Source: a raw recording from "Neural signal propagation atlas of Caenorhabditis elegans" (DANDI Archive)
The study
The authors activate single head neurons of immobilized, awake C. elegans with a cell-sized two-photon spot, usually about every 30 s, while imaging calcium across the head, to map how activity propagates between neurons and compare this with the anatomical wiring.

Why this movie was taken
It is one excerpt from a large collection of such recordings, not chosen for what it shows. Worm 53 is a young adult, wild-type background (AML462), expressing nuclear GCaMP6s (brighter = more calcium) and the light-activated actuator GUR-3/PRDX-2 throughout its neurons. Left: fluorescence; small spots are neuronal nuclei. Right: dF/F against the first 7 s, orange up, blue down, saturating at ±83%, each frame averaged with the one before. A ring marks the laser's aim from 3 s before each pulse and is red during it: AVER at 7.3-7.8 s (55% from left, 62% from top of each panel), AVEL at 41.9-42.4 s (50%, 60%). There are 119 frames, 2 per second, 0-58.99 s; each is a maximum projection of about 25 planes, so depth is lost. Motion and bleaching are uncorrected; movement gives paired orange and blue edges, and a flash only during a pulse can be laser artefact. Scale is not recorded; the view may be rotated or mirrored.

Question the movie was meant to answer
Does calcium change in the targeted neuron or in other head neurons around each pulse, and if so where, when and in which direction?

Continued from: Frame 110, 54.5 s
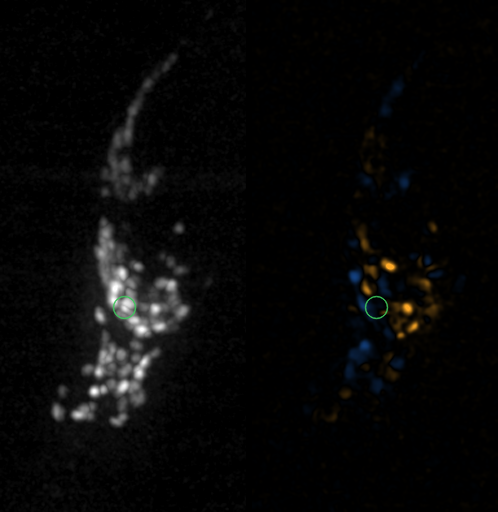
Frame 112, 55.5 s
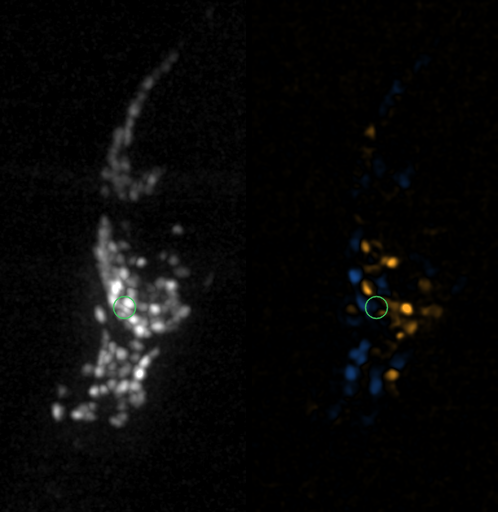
The head is settling back after its brief shift, and the inner neuron level with AVEL comes through it still strongly active. Its core is slightly fuller at 55.0 and 55.5 s, over 13 s after pulse onset, so its slight shrinkage at 54.5 s was not the start of clearance. Sustained depolarization remains the best reading. The bright nucleus behind AVEL also stays high, but AVEL still sits at or slightly below baseline, with only a faint rim, so the source of that drive is unresolved.

As the paired edges among the flank nuclei fade, the front-group nucleus regains a compact positive signal and the small neuron farther back separates again from a weaker adjoining signal. This rapid recovery supports displacement rather than repolarization at 54.5 s.

The late-rising nucleus near AVER returns from a sharp streak to a diffuse, moderate signal, in line with the slow loss of calcium it has shown since about 52 s. Other front-group nuclei stay dim, with no clear evoked inhibition.

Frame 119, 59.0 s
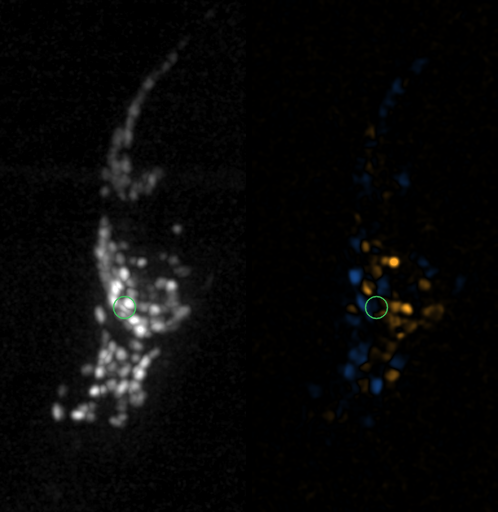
The inner neuron level with AVEL is still active, 17 s after pulse onset, with no clear loss of calcium. Its core dips at 56.5 s together with striped edges among the flank nuclei, which is probably movement, and a slightly weaker last frame is within its flicker. The bright nucleus behind AVEL is still well above its pre-pulse level, though its dF/F has eased since about 53 s, and the nucleus bordering AVEL's ring has kept the step it gained during the pulse. AVEL's own nuclei stay at or slightly below baseline, so activation of the intended cell was never confirmed. These neurons are the best candidates for a response, but one trial cannot exclude spontaneous activity.

Weak signal between AVEL and the active neuron has grown into a distinct lobe by 59.0 s, a late rise of unknown cause. The small neuron farther back smears with the same shift and then returns as the brightest, most compact signal; its activity began well before AVEL's pulse, which cannot explain it.

The late-rising nucleus near AVER ends weaker and more diffuse after a steady fall over 7 s, which fits slow calcium clearance. Dimming in the front group predates the pulse and partly reverses in one nucleus, so evoked inhibition remains unsupported.

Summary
In the worm's head, neurons signal to one another through synapses, gap junctions and neuropeptides. Nuclear GCaMP6s reports the resulting calcium slowly. GUR-3/PRDX-2 was meant to depolarize AVER at 7.3 s and AVEL at 41.9 s. In other work, AVE promotes backward movement. The tapering ventral cord shows that the nose is at the other end, with AVE probably just behind the nerve ring.

AVER's bright nucleus gave no convincing sustained rise. A small nucleus inside the laser's ring rose from about 8.5 s, nearly doubled by 21 s and lost half its gain by 27 s. A neuron just outside the ring was faintly raised from the pulse, climbed steeply from 9.5 s, tripled by 12.5 s and halved its gain by 16.5 s. The signal that appears nearby from 32.5 s belongs to a different nucleus, closer to the nerve ring.

A small neuron farther back, intermittent at first, held high calcium from about 26 s to the end, apart from dips during movement. At AVEL's pulse the nucleus at the aim flashed briefly and one bordering the ring stepped up by about 30% and stayed up. Two adjoining neurons level with AVEL rose from 44 and 45 s, and a bright nucleus behind AVEL from 46.5 s.

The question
Yes, calcium signals change around both pulses, mostly upward, but the named targets are not confirmed. After AVER's pulse, a nucleus inside the ring and one beside it rise (8-12.5 s). After AVEL's, a nucleus at the ring's border steps up at once (42.0 s) and three others climb (44-48.5 s): an outer one that peaks near 47 s, and an inner one and one behind AVEL that remain raised at 59.0 s.

The rearward neuron's plateau starts too late to assign to AVER and precedes AVEL's pulse. Smooth dimming of nuclei on the ventral-cord flank begins about 3-5 s after AVER's pulse (10-12 s), but drift is possible; dimming in the front group starts near 29 s, away from either pulse. With one pulse per target and rises also occurring between pulses, these are candidate responses, not demonstrated propagation.

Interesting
1. Nuclei in or at the edge of each ring change before or with more distant ones, while the bright nuclei nearest the aim's centre do not rise lastingly. The laser may have activated a neighbour or a cell at another depth. In other recordings of this dataset, targeted neurons also climb over several seconds, so a lag of 2-3 s does not separate relay from direct activation. I am confident of the rises, but not of their cause. Repeated, sham and displaced pulses with NeuroPAL identification would help; unc-31 mutants would test dense-core-vesicle signalling.

2. The rearward neuron holds high calcium for over 30 s, with a weaker companion. This could reflect a persistent intrinsic state or peptide modulation. I am fairly confident of the plateau; coupling is a guess. Longer unstimulated recordings and direct stimulation of each cell would test these.

3. The nucleus bordering AVEL's ring loses about half its brightness from 12 s, then partly recovers in the pulse frame, while other dimmed nuclei stay low. This could be falling activity reversed by direct activation, or a lasting effect of light on fluorescence. My confidence in the step is high, in its meaning low; a calcium-insensitive nuclear marker and worms lacking GUR-3/PRDX-2 could separate these.

